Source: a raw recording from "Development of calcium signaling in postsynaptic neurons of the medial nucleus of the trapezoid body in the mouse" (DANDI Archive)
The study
The MNTB is an auditory brainstem relay of glycinergic neurons, each driven by a giant glutamatergic synapse, the calyx of Held. Calcium was imaged in slices from mice aged one day to three weeks, spanning hearing onset at about day 12, while receptor agonists or trains of electrical stimuli were given, to ask how receptor-driven calcium signalling changes with age.

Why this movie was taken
One of many recordings; this one is from a female at postnatal day 22. DHPG, a group I metabotropic glutamate receptor agonist, is the labelled drug, but the file was named NMDA when acquired, so the drug is uncertain. Application times and doses are not stored. Widefield GCaMP fluorescence brightens as calcium rises. Left: fluorescence, not bleach-corrected. Right: change from the first 40 s, roughly bleach-corrected using the last 40 s (dark grey none, black -4.8%, white +14.3%), smoothed, without background subtraction. Motion is not corrected: paired light and dark edges suggest movement, slowly darkening cells may be bleaching, and bands or uniform shifts may be optical. The clip runs 0 to 595.4 s in 100 frames, about 6 s apart (every second raw frame), binned 4x4. Scale not recorded; the view may be rotated or mirrored.

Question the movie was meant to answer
Does fluorescence in MNTB cells at this age change during the recording in a way that suggests a calcium response to the drug, and if so when and in which cells?

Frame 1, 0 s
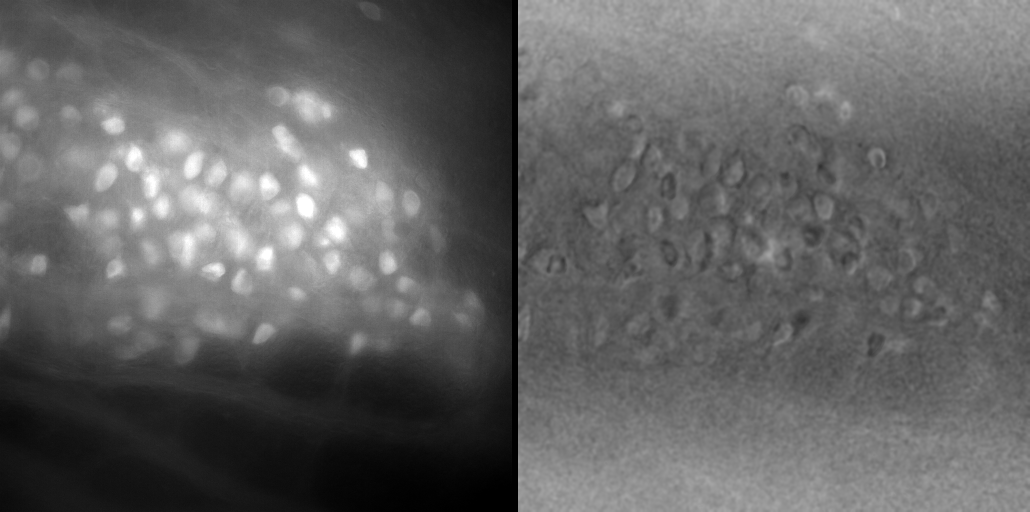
The MNTB principal neurons lie packed together as a cluster of rounded, GCaMP-expressing somata, bordered by dim tissue with faint streaks that are probably fibre tracts. From other work, each neuron receives one calyx of Held, whose glutamate drives AMPA and NMDA receptors to fire precisely timed spikes; the cell then releases glycine onto other auditory brainstem nuclei. Calcium enters through NMDA receptors and voltage-gated channels, whereas group I mGluRs, the target of DHPG, act through Gq and IP3 to release it from the endoplasmic reticulum. Pumps and exchangers clear it again. At P22, ten days past hearing onset, these receptor routes may be weaker than in the neonate, and the drug challenge tests that.

The neurons now appear to be at rest. Somata differ widely in brightness, which could reflect expression, depth or resting calcium, so a bright cell is not necessarily an active one. Against the first 40 s, most cells differ little, and many show only paired light and dark rims, suggesting slight tissue movement. One small patch between central somata is brighter than its baseline; it could be a process or glial cell with raised calcium, or a focus shift. No coordinated response is evident.

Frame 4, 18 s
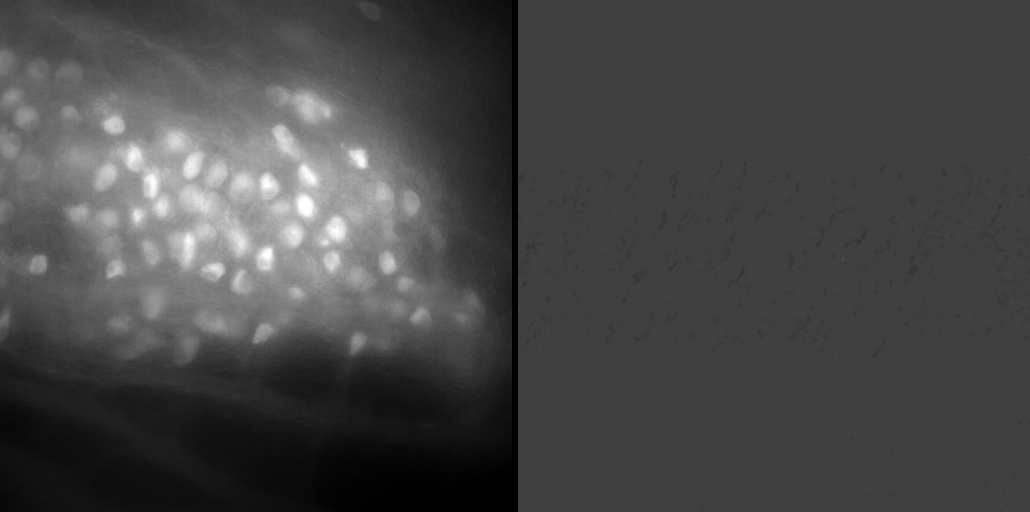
The MNTB neurons stay at rest, with no soma brightening and no rise spreading through the nucleus, so there is no sign yet of either NMDA receptor influx or mGluR-driven store release. Somata keep their positions and relative brightness.

The raised patch between central cells is the one structure that clearly changes: it drops steadily from about 6% to 2% above its surroundings over 18 s. The paired rims weaken too, but the tissue is almost still, so settling alone does not readily explain the patch. A falling calcium level in one process or glial cell fits, as pumps would clear an earlier rise; a small focus change confined to that depth is also possible.

The almost featureless difference image is not evidence of unusually steady calcium: this frame lies inside the baseline window and is probably close to the baseline itself. The resting state therefore rests on the unchanged somata, and small fluctuations could be missed.

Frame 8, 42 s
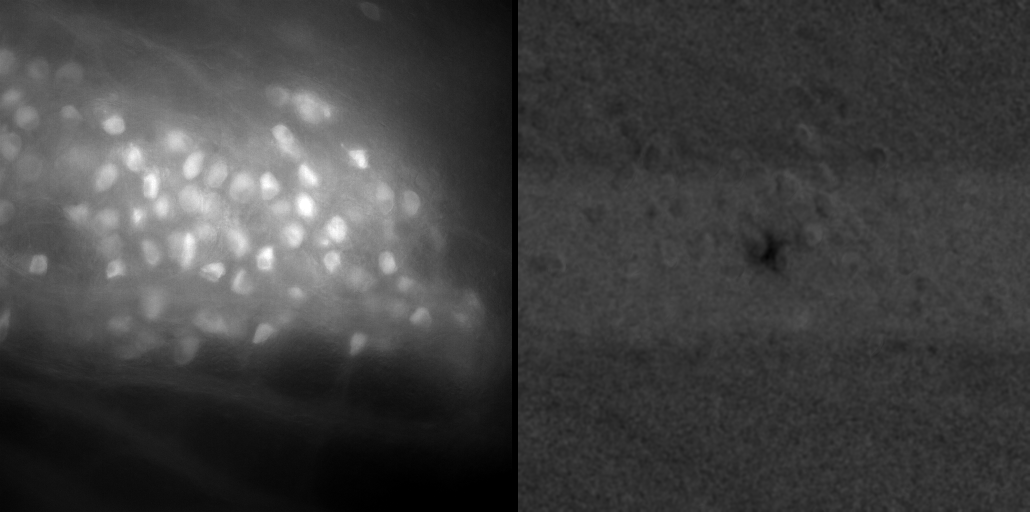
The MNTB neurons remain at rest, while a small star-shaped structure between central somata steadily loses fluorescence. It is faintly below its baseline by 24 s and deepens to a few percent below by 42 s, with short arms reaching between the neighbouring cells. The radiating shape suggests an astrocyte whose calcium is falling, probably as pumps return it to the endoplasmic reticulum or out of the cell; nothing here identifies the cell type.

This seems to be the patch that was raised at the start, so the baseline would include its elevated phase and "below baseline" need not mean below rest. It keeps darkening in one smooth course while the soma rims stay weak and the tissue hardly moves, which further supports a local calcium decline, although a local focus change remains possible.

No soma brightens as a whole, and the broad horizontal bands cross cells and tissue alike, so they are probably optical. There is still no neuronal drug response.

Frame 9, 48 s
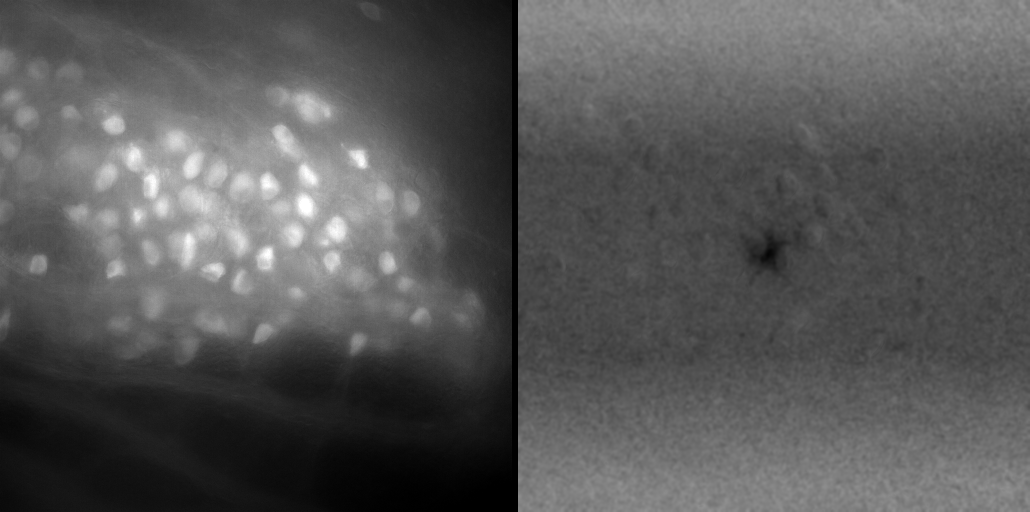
The MNTB neurons stay at rest: no soma stands out from the tissue around it, and only the faint paired rims remain. Tissue beyond the nucleus becomes several percent brighter within 6 s, but as smooth bands running straight across the field and ignoring cell and nuclear borders, so this is probably a lighting or camera change. A calcium rise through NMDA receptors or from mGluR-driven stores should instead pick out GCaMP-expressing somata.

The star-shaped structure stays low, about as dark against its surroundings as at 42 s, so its decline may be levelling off. Its core and fine arms between the somata keep their shape despite the lighting shift, which supports a change confined to one branched cell, probably an astrocyte settling to a lower calcium level after the raised phase at the start. Its identity and a local focus change both remain open, and nothing links it to the drug.

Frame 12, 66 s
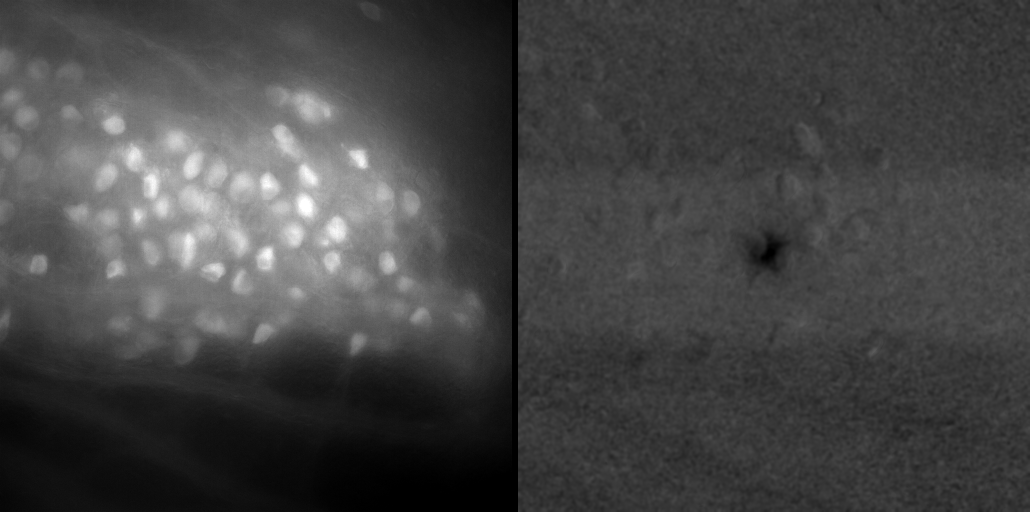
The MNTB neurons still show no calcium response. A few somata near the star-shaped structure and toward the nuclear border look marginally lighter, but mainly along one edge, as does one cell at the nucleus's lower margin at 66 s. Slight tissue drift explains this better than NMDA receptor influx or mGluR-driven store release, which should brighten whole somata. The brightening beyond the nucleus at 48 s is gone within 6 s and its banding even reverses, confirming that it was optical.

The star-shaped structure stays low through these lighting changes, and its core and arms look slightly darker and fuller by 66 s, so my suggestion that the decline was levelling off at 48 s was probably premature. If this is an astrocyte, its soma and processes are probably still clearing calcium together after the earlier raised phase. The core is now close to the display's lower limit, so further falls would be hard to see, and a local focus change is not excluded.

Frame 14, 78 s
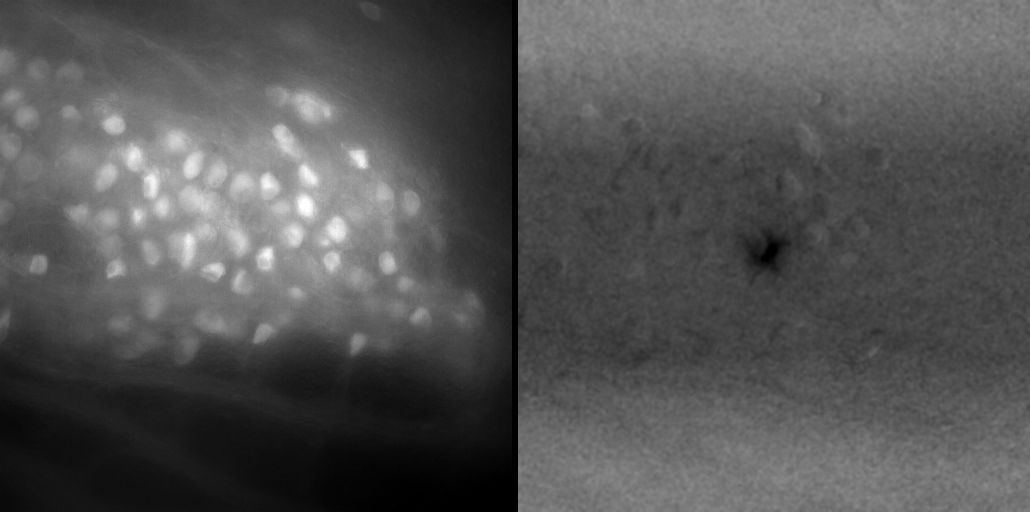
The MNTB neurons remain at rest through 78 s: their somata keep their relative brightness, and none rises as a whole. A few near the nucleus's upper border show slightly clearer paired light and dark edges, which fits continued slow tissue drift better than NMDA receptor influx or mGluR-driven store release. The tissue on both sides of the nucleus brightens abruptly between 72 and 78 s, but in smooth bands that ignore cell borders, much as at 48 s, so this is a repeat of the optical shift and not a drug response.

The star-shaped structure, probably an astrocyte, stays low, with its core and arms in place. It looks slightly darker at 78 s, but the tissue around it dims too and the core is at the display's floor, so further calcium loss cannot be claimed. A stable low level, with calcium entry and release balanced by clearance, would fit. The lack of a matching bright edge argues against simple sideways movement, though not against a local focus change.

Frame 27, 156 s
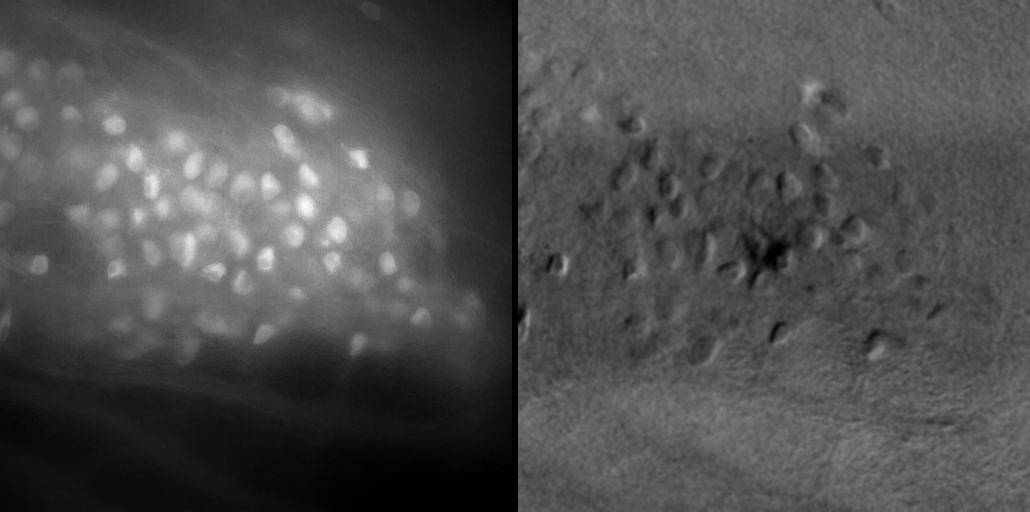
The MNTB neurons still show no general calcium response; instead, the slice shifts slightly between 114 and 120 s, with a further small step by 138 s. Somata across the nucleus then gain a dark edge on one side and a light edge on the other, mostly in the same direction, and keep them through 156 s. NMDA receptor influx or mGluR-driven store release should brighten whole somata, but their fluorescence barely changes. A change in bath flow as drug arrives could nudge the slice, but that is a guess.

Two spots change before the shift. One beside the bright cell cluster at the nucleus's upper border brightens by 90 s and persists; its dark partner lies on the opposite side from those of most other cells, so it could be local deformation or a calcium rise in one cell or process. A dim soma in the far upper part of the nucleus lightens slowly across its whole body from about 78 s, by roughly a tenth, which could be a slow calcium rise in one cell.

The star-shaped structure, probably an astrocyte, stays low. Its dark arms look broader and longer from 120 s, but this coincides with the shift, so movement or refocusing may explain it better than calcium falling further along its processes.

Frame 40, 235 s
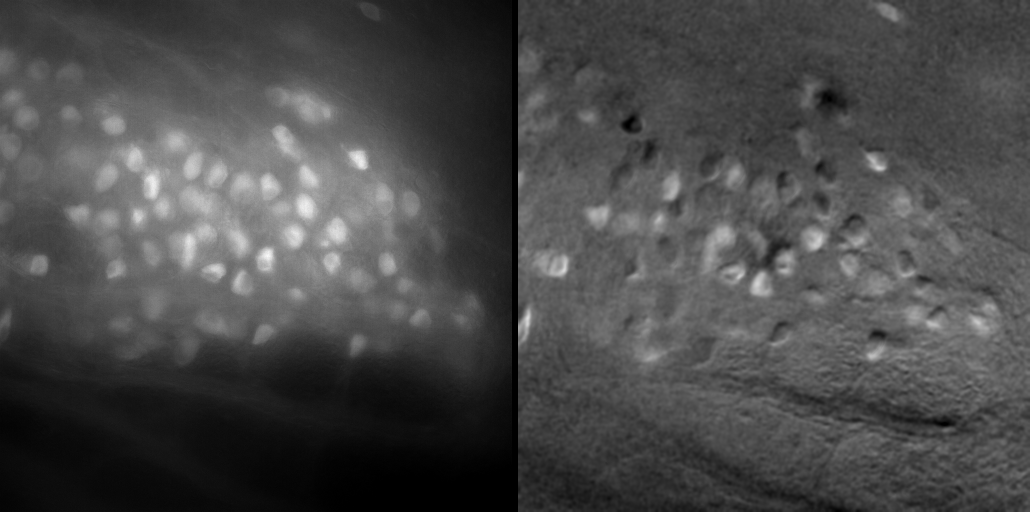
A subset of MNTB neurons now probably raises its calcium, the first candidate drug response. Between about 186 and 223 s roughly a third of the measurable somata brighten, many around the star-shaped structure, others toward the tapering end of the nucleus and in its opposite half; some gain up to 40% of their brightness above surrounding tissue. One isolated cell beyond the upper border leads, first lighter at 186 s; its type is unknown. Most risen cells stay up through 235 s. The rise fits NMDA receptor influx, or mGluR-driven store release followed by calcium entry, and cannot tell them apart. The uneven response could reflect receptor levels or drug access.

The tissue also deforms slowly, more at the tapering end than in the opposite half: fold-like lines sharpen below the nucleus and several somata near the upper border darken. Yet the risen somata still brighten when followed as they move, their interiors and edges gain alike without sharpening, and the comparable shift near 120 s raised no soma. Sideways movement therefore cannot explain the rise; a focus change is less likely but not excluded.

The star-shaped structure's dark arms shrink from 210 s, perhaps as its calcium recovers, though refocusing or light from brightened neighbours could also explain this.

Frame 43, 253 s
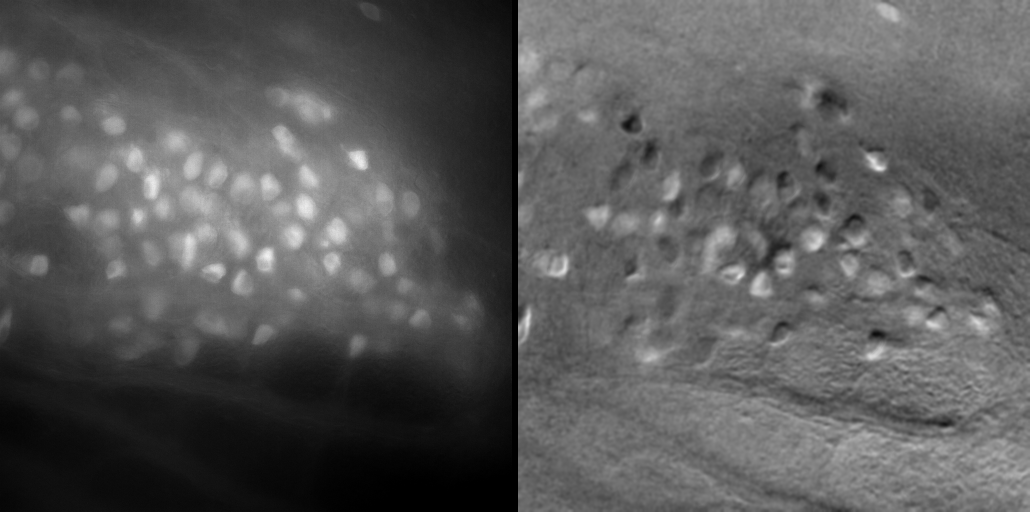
The candidate MNTB neurons hold most of their raised fluorescence through 253 s, and no clearly new cell joins, although two somata that rose late are still climbing. Several somata around the star-shaped structure remain bright across most of the cell body. The isolated cell beyond the upper border, which led the rise, has instead been falling since about 205 s, as pumps and exchangers would produce once entry or release slows. Ongoing agonist could hold calcium up in the other cells. A lasting focus change could also give a step without recovery, so persistence alone does not establish a drug response.

I was probably too generous in counting lower- and outer-margin cells as candidates at 235 s: several keep a dark cap opposite a bright edge, as displaced somata would, while the fold-like lines beside them persist.

The tissue on both sides of the nucleus brightens between 235 and 241 s, but again as smooth bands that cross cell borders, so this is the recurring optical shift. The star-shaped structure has lost most of its dark arms. What stays dark is increasingly a patch capping the soma beside it, so calcium in the structure may have returned toward its starting level.

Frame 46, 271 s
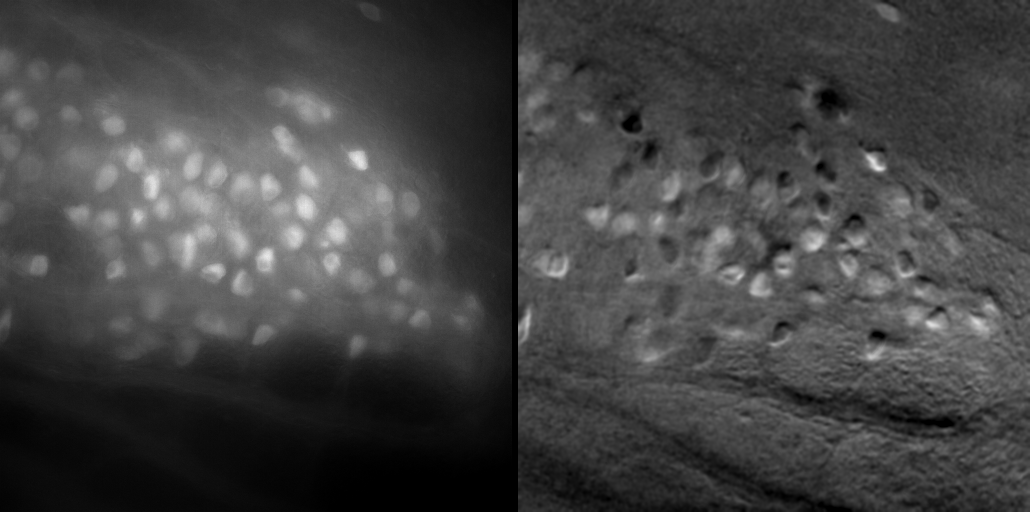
The candidate MNTB neurons stay above their pre-rise level but are now sagging from it. About a minute after the rise, several somata around the star-shaped structure remain bright across most of the cell body, yet some have lost close to a tenth of their brightness above surrounding tissue since 235 s, more than the slow fading of their neighbours, and the isolated cell beyond the upper border has fallen further. Each cell declines at its own pace, and no new cells join. A rise followed by a slow, uneven decline fits entry or store release being overtaken by extrusion, or receptors desensitizing; a single lasting focus step would not by itself produce it, although slow drift could contribute. The somata with dark caps and the fold-like lines below the nucleus persist, so the tissue has not moved back.

The surrounding tissue dims, brightens and dims again at successive samples, in bands on either side of the nucleus that spare tissue level with its centre, so this is optical. The star-shaped structure's own outline has almost gone. The dark patch left beside it sits on the trailing edge of a neighbouring soma and is probably that soma's displacement cap, so the structure's fluorescence has probably recovered toward its starting level.

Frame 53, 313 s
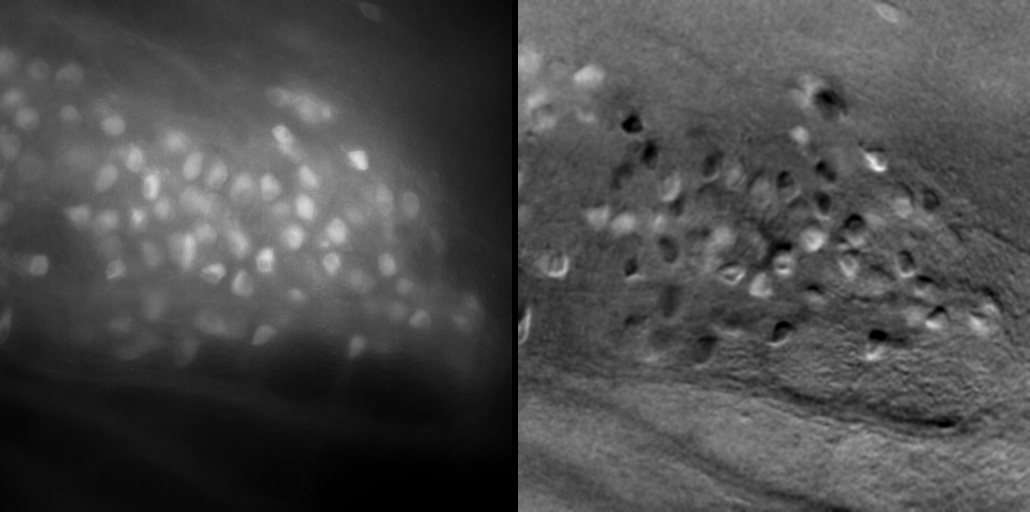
Three MNTB somata, probably principal neurons, now raise their calcium one after another, the most distinct single-cell events so far. A dim soma on the flank of the nucleus nearer its tapering end switches on between 283 and 295 s, gaining about three quarters of its brightness above surrounding tissue before starting to fall. A soma just below the bright cluster at the upper border rises more weakly between 289 and 301 s. Another, in the opposite upper part of the nucleus, begins rising by about 301 to 307 s and climbs further by 313 s. All brighten as whole cell bodies, without a dark partner, while their neighbours hold still, so movement is a poor explanation. Such staggered onsets could reflect uneven IP3-driven store release, drug access or spontaneous firing that opens voltage-gated channels; they do not identify the receptor or prove a drug effect.

Most somata around the star-shaped structure remain raised while slowly fading, and a few toward the lower and outer margins fade faster, either clearing calcium or refocusing. The dark patch beside the structure persists as a cap on the neighbouring soma and no longer reports the structure itself. The surrounding tissue's brightening by 277 s is again optical.

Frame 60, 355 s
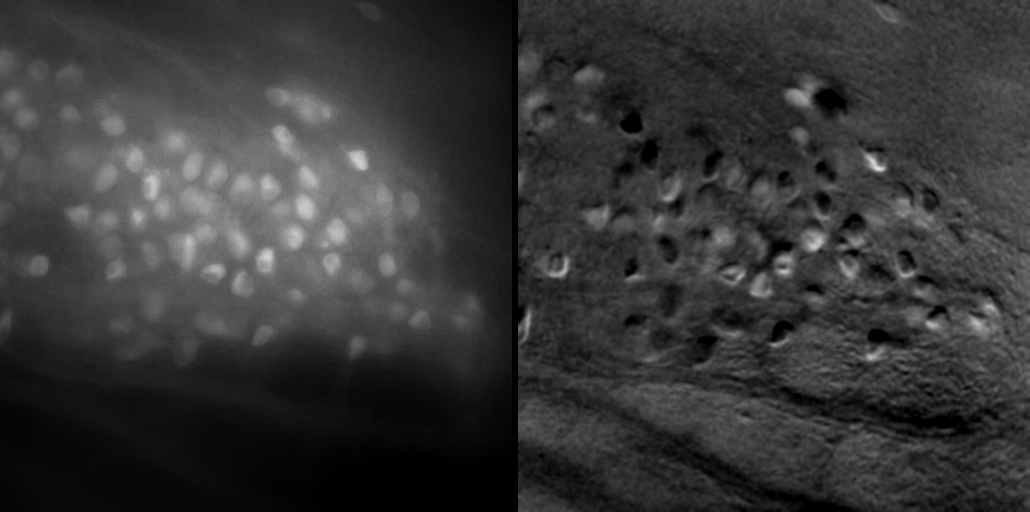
Individual MNTB cells now switch calcium up and down on their own schedules, which strengthens the case for real signalling. One cell at the edge of the bright cluster on the upper border rises abruptly between 319 and 325 s, by nearly half of its brightness above surrounding tissue, becomes distinct in the raw fluorescence and stays raised. A soma in the row on the far side of the nucleus from it holds its rise to about 337 s, then falls almost to baseline by 355 s, while its adjoining neighbour stays raised. A focus shift or optical change should affect such neighbours alike.

The soma below the cluster that switched on before 301 s also fades, probably as pumps and exchangers outpace entry or release. Staggered, reversible rises suit IP3-driven release or bouts of firing better than uniform NMDA receptor influx, but neither receptor nor drug timing is established.

Several somata around the star-shaped structure stay raised as they slowly fade. The structure itself no longer shows its dark, armed outline, only the cap of a displaced soma. The dimming of the tissue outside the nucleus at 355 s is optical.

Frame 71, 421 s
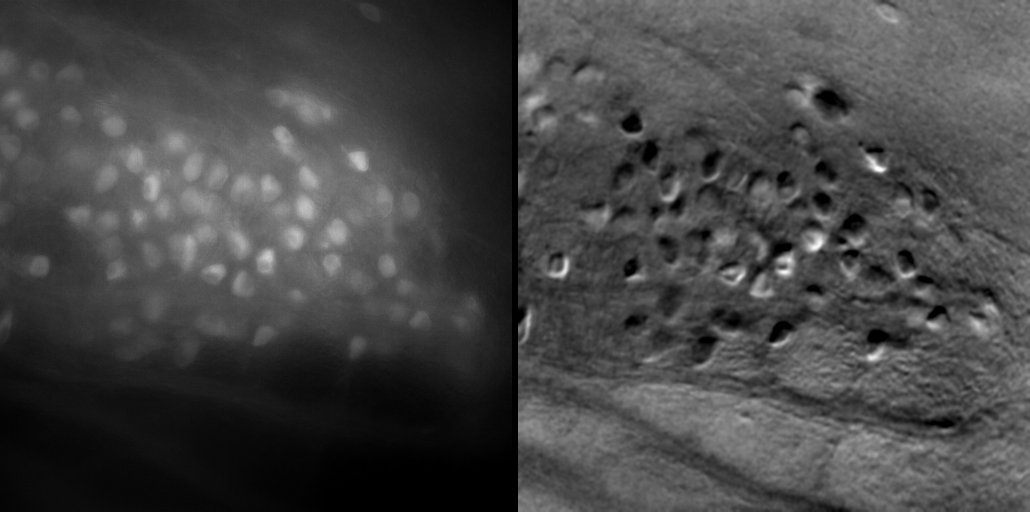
The MNTB cells that raised calcium latest are now returning toward baseline, as expected when pumps and exchangers outpace entry or store release. The dim soma on the flank nearer the tapering end holds its rise to about 361 s, then drops back within about 20 s. The soma in the far upper part of the nucleus fades gradually and has lost most of its rise by about 397 s. The cell beside the bright cluster, which switched on by 325 s, stays raised longest, then shrinks to a weak remnant between 397 and 421 s and is less distinct in raw fluorescence too. These separate declines support cell-specific signalling, either store release or firing that has stopped; drug washout is possible, but its timing is unknown. The soma still raised in the far row at 355 s retreats more slowly toward a bright edge.

One soma beside the star-shaped structure stays bright throughout, whereas a few nearby candidates show stronger dark and bright edges as the tissue creeps further, so displacement adds to their appearance. Several other somata darken across their bodies, which could reflect bleaching, refocusing or falling calcium. The surrounding tissue's brightening by 361 to 367 s is optical, and makes the nucleus look darker by comparison.

